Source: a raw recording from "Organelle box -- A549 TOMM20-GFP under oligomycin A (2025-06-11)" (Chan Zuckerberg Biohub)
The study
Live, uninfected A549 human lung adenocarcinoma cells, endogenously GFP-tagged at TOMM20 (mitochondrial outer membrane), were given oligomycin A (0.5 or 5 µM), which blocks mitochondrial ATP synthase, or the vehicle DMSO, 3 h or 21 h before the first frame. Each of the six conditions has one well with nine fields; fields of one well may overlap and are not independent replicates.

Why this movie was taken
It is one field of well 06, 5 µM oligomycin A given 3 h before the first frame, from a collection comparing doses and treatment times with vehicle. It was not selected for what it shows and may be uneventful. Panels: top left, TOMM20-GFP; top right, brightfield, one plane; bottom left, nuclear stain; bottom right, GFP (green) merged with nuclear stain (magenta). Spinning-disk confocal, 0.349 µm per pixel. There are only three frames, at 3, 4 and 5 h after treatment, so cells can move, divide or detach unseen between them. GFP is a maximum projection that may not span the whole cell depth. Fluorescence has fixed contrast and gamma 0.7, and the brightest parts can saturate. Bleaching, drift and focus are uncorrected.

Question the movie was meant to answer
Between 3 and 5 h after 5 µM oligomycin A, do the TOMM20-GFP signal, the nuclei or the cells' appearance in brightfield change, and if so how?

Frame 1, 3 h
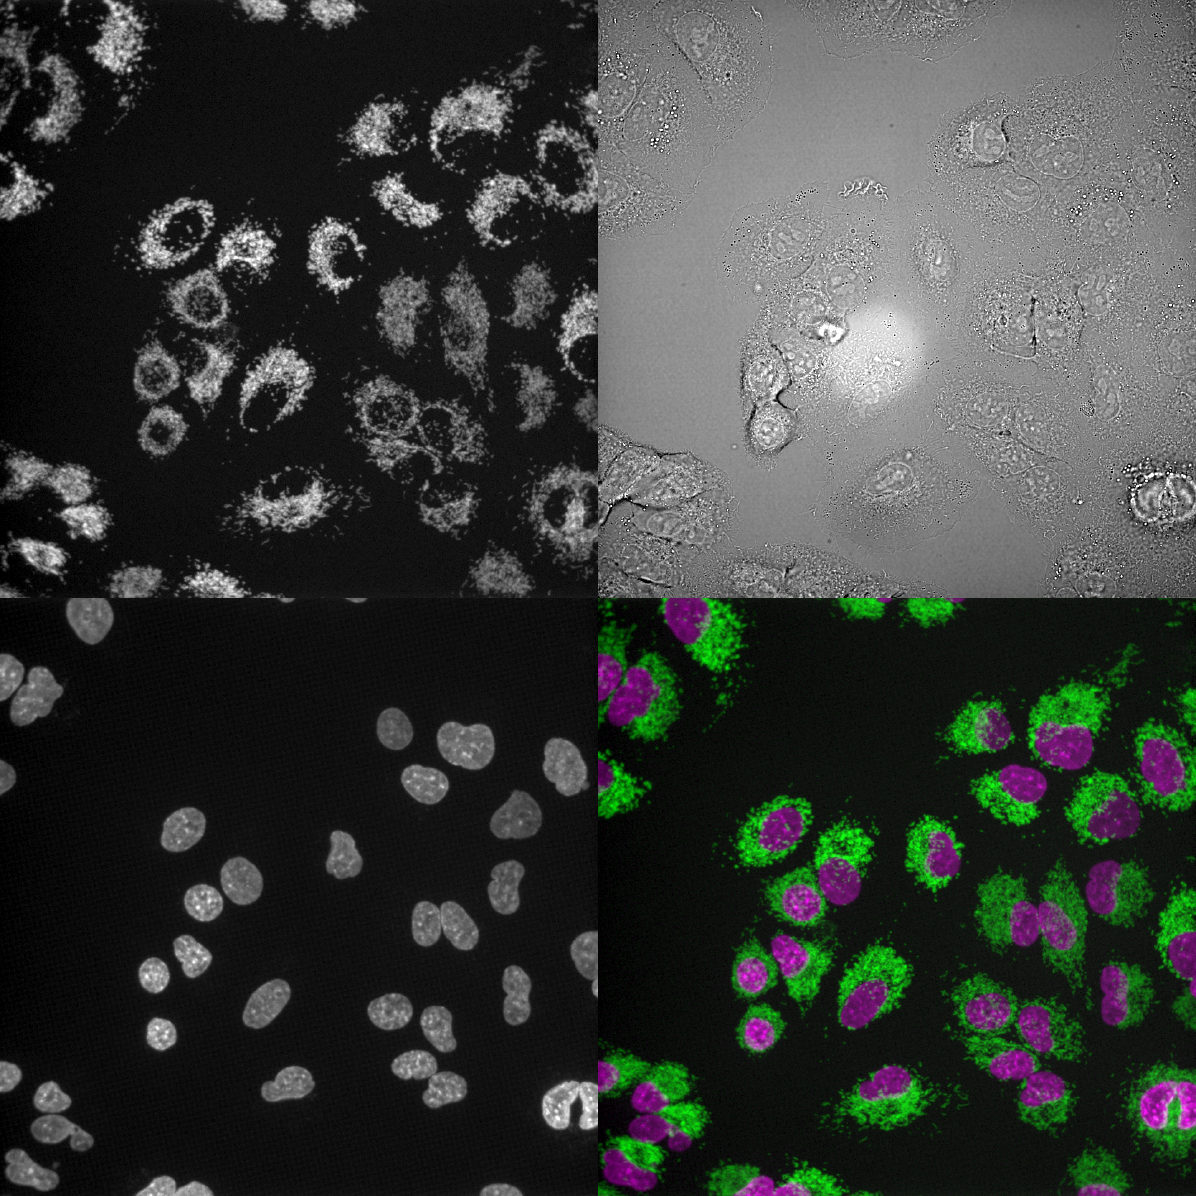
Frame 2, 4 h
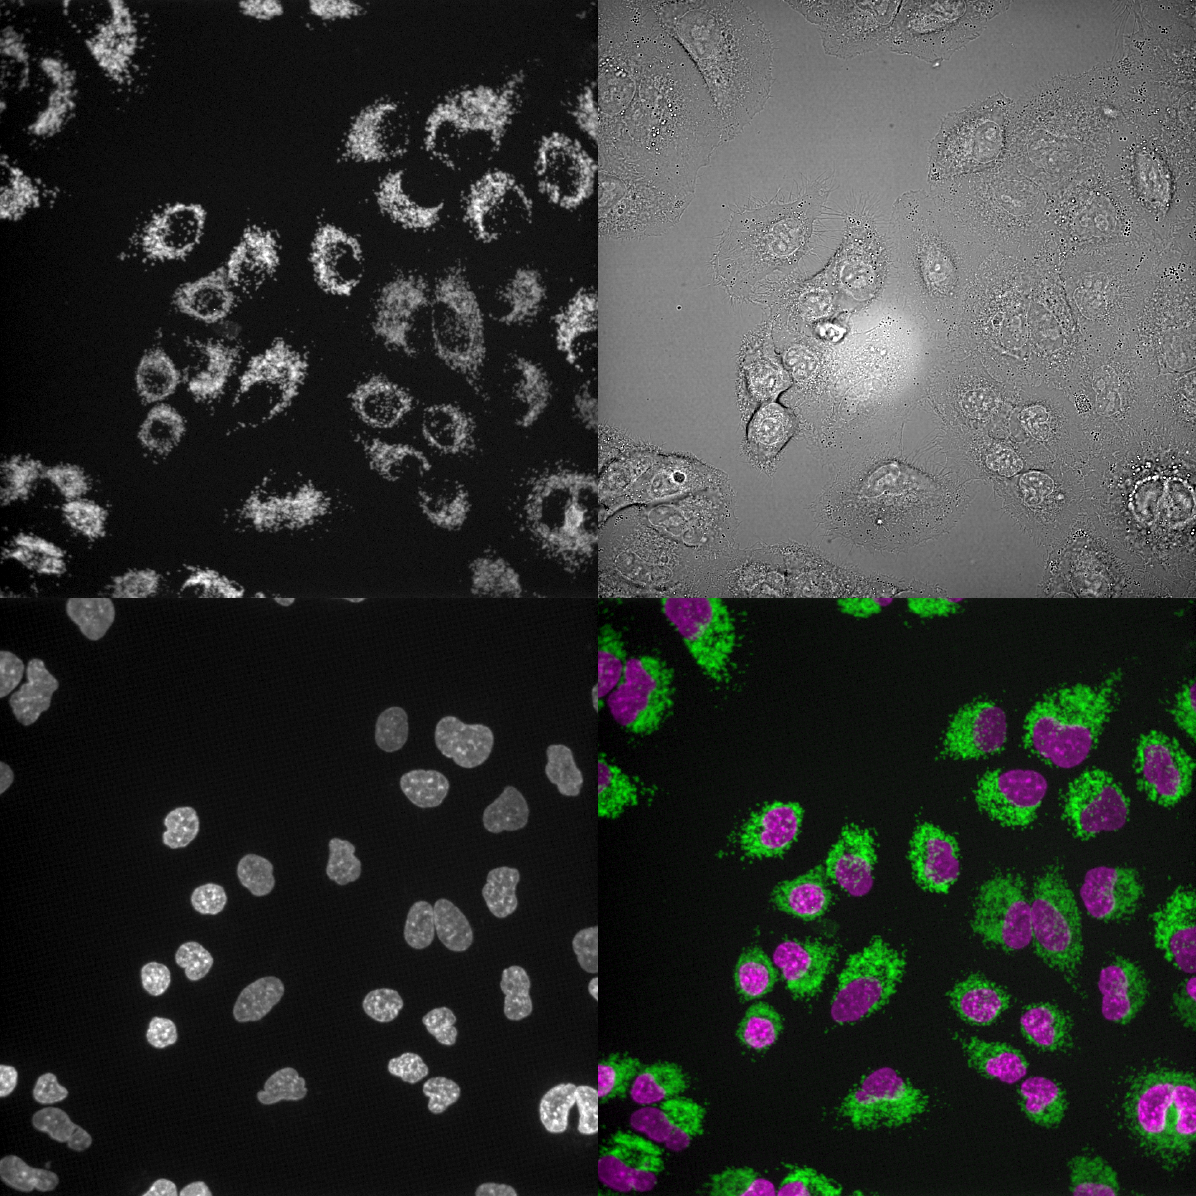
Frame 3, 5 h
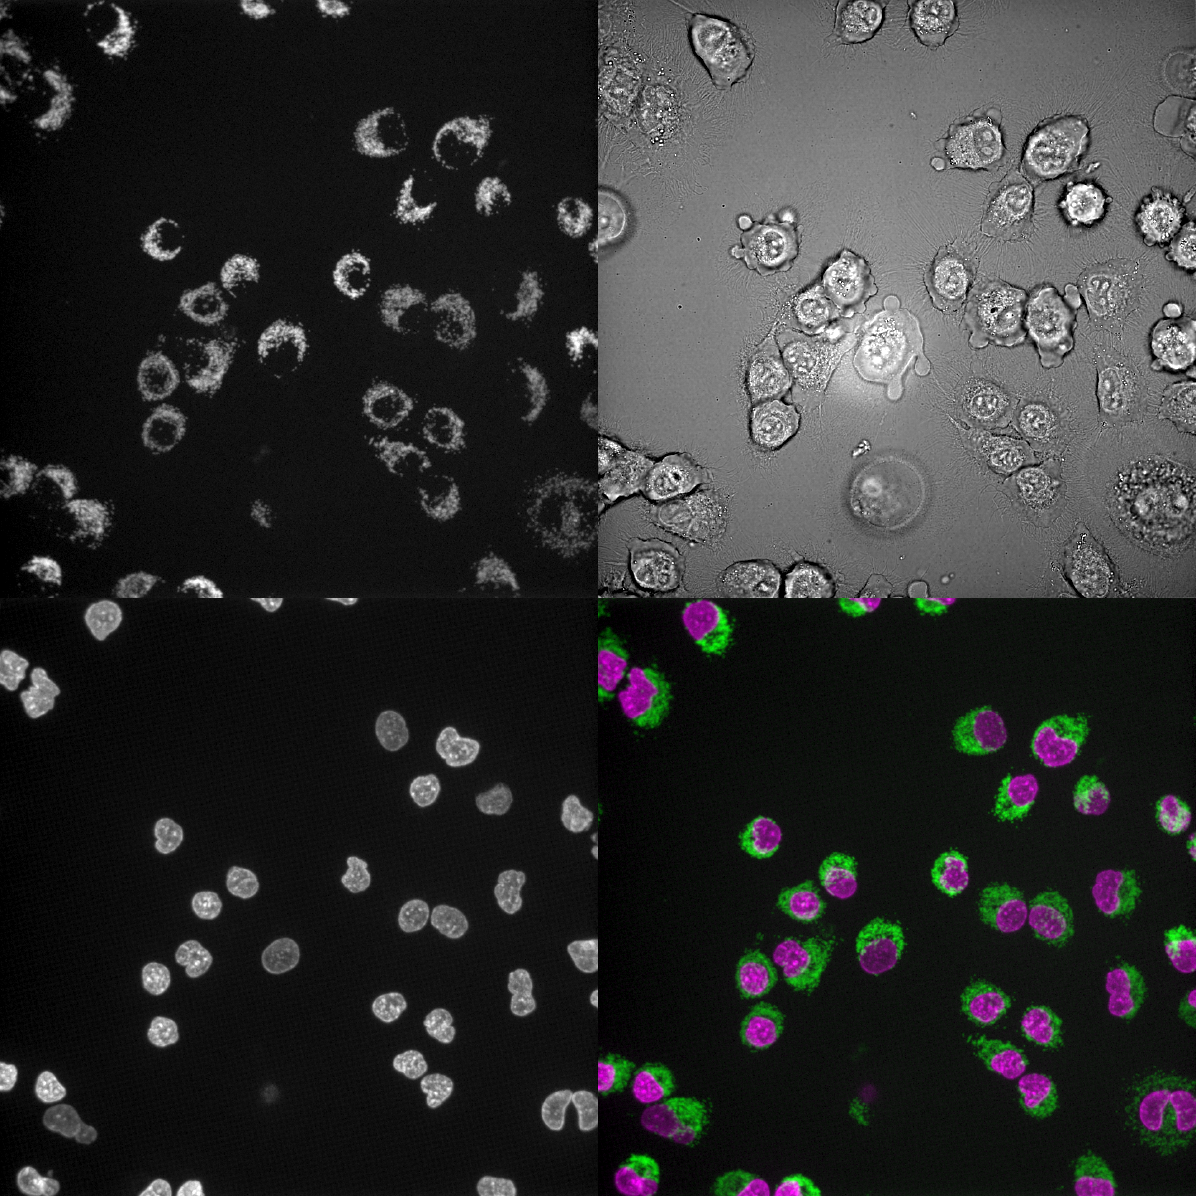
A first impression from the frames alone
Giant or binucleate cell loses TOMM20-GFP and nuclear stain in place, while its nuclear outline stays sharp. Seen: at 3 and 4 h this cell has the brightest nuclear stain in the field and a broad TOMM20 halo. By 5 h both signals are much dimmer (notes: about 70% of TOMM20 lost). The two nuclear masses keep their size, shape and a crisp outline, and the mitochondrial area stays broad. Most neighbours do the reverse: the area shrinks and local brightness holds. Brightfield shows a flat, granular body with a faint arc next to it, possibly lifted membrane. Inference: a sharp nucleus argues against simple defocus, so real loss is likely. Candidates are membrane rupture with dye and protein loss, proteolysis at the outer membrane, or GFP quenching in an acidified cytosol. A large, probably polyploid cell may fail by a different route.

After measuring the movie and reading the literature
A giant cell dims as some neighbours do
Between 4 and 5 hours after a high dose of oligomycin, one very large cell lost over half of its mitochondrial label and DNA stain, but its nuclei shrank too, and 12 of 109 other nuclei in the same well lost both signals by a looser measure, most in cells that look swollen and dying, so a death route special to giant cells is not supported.

What cannot be tested comes first. There is no membrane-impermeant dye, z-stack or frame between 4 and 5 h, so membrane rupture and its cause are inference.

The giant two-lobed cell really fades after 5 µM oligomycin. From 4 to 5 h TOMM20-GFP falls by 65% and summed nuclear stain by 56%. Its mitochondria stay spread. But its nuclei do not keep their size: they lose 24% of their area, the chromatin becomes smooth and a rim stands out. This looks like a nucleus changing in a dying cell.

It is not alone, though it is extreme. Twelve of 109 other nuclei in the well lose both signals by a looser criterion, and four reach its severity by summed signals. Ten of the 12 cells show a pale skirt, bleb or balloon in brightfield (unblinded scoring). Only five share most of the pattern, none loses chromatin texture as strongly, and nine come from one field. The single match in the main field kept its GFP brightness and is not a real match. The largest nuclei show no excess (2/22 against 10/87, p=1.0), though that cannot exclude a moderate effect.

The control is mixed. No DMSO nucleus meets the absolute criterion (0/39), but stain rises in DMSO, and after normalising, 7/39 do against 12/109. So dual loss by stain mean is not shown to depend on oligomycin. GFP dimming is stronger in the well: GFP brightness falls below 0.55 in 29/109 against 1/39, and both summed signals are lost in 21/109 against 1/39. These are cells of one well per condition, not replicates.

Light is a plausible contributor. In two overlapping fields the doubly lit cells were dimmer in GFP and more often lost both signals in one field (7/17 against 2/27, p=0.017), not clearly in the other (p=0.33); these are largely the same cells, and the GFP loss itself did not differ. DMSO cells also round up and dim.

The maximum projection may miss depth, so a moved or thickened cell could lose apparent signal. The sharp nuclear edge argues against this without excluding it. Other edge nuclei exclude shading. Saturation at 4 h would hide loss, not create it.

I put necrotic death without a giant-specific route at about 65%. No paper accompanies the record. The nearest paper opened, PMC6100089, ties GFP loss in A549 cells to membrane-compromised death; PMC3513597 reviews blebbing, swelling and rupture in ATP-depleted cells. What is left as new is one example with TOMM20-GFP and nuclear stain fading together.

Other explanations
1. Light dose (about 45% as contributor, 15% alone). For: fields 001002 and 002001 overlap (stain correlation 0.975), so their shared cells were lit twice per time point. There GFP is dimmer at 4 h (40 v 49, p=0.05; 33 v 50, p=0.0005) and dual loss commoner: 7/17 v 2/27 (p=0.017) but 4/15 v 1/14 (p=0.33), largely the same cells. GFP-sum loss itself did not differ (p=0.2 twice). DMSO cells also round up and field GFP falls to 0.42. For this cell: main-field GFP is dimmer at lower right, 35 v 52, but no opened field overlaps it, so a second exposure is unknown.

2. Defocus or part of the cell outside the projection (about 20% as main cause). For: its brightfield detail is blurred at 5 h. Against: nuclear edge sharper, stain sum more than halved. The z-stack is needed to decide.

3. Edge shading (<3%). Other edge nuclei in the field change by 1.00-1.67 in stain; dual loss in 2 of 24 edge nuclei of the well.

4. Polyploid/binucleate-specific failure (about 5%). Against: dual loss 2/22 of largest nuclei v 10/87 of others, p=1.0, though 22 nuclei cannot exclude a moderate effect and nuclear area is a poor proxy for binucleate state. For: larger nuclei lose more surrounding GFP (rho -0.37, p=0.00009), but the trend is also in DMSO (r -0.65).

5. Proteolysis or acid quenching (about 15% as contributors): untested; neither alone explains stain loss.

6. Relaxation of very bright stain: bright nuclei gain less in all fields (r -0.58 to -0.92), but all 13 bright nuclei in the DMSO and 0.5 µM fields stay >=0.92.

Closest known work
Nearest: PMC6100089 (opened, passages). A549 cells with GFP under toxins: GFP loss goes with membrane-compromised cells, while apoptotic cells keep GFP; attributed to leakage, loss and degradation. Same: cell line, GFP loss at necrosis. Differs: GFP is not described as an outer-membrane fusion, plate reader and flow cytometry, other toxins, no single-cell DNA-stain course. Left as new: only a single-cell example with TOMM20-GFP and nuclear stain fading together under oligomycin, in one giant cell.

PMC3513597 (opened, passages): review of ATP-depletion oncosis; blebbing, swelling and rupture. No TOMM20 or stain readout.

PMC11468280 (opened, passages): live Hoechst imaging and phototoxicity; relevant to the light rival, though the record does not name the stain.

PMC3599614 (opened, one short passage): Hoechst over 6 h in neurons; no dimming result seen.

Openings only: PMC4246133, UV bleaching and photoconversion of DNA-bound Hoechst 33258; PMC10178167, oncotic necrosis of A549; PMC10739852, screen on polyploid giant breast cancer cells.

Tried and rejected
Edge shading: rejected. Simple defocus: disfavoured, not excluded. Link with nuclear size: no excess (p=1.0). Second view of the giant cell: no convincing overlap with any opened field. Overlap-field cells as independent repeats: rejected, same cells. DMSO as a clean negative for dual loss: rejected because its stain rises; normalising gives 7/39. Tracking drops cells: 33 of 37, 44 of 47, 20 of 27 and 29 of 39 nuclei matched in the well-06 fields, so cells that detached or moved far are missed. A check stopped before its 0.5 µM section; a check redid it.

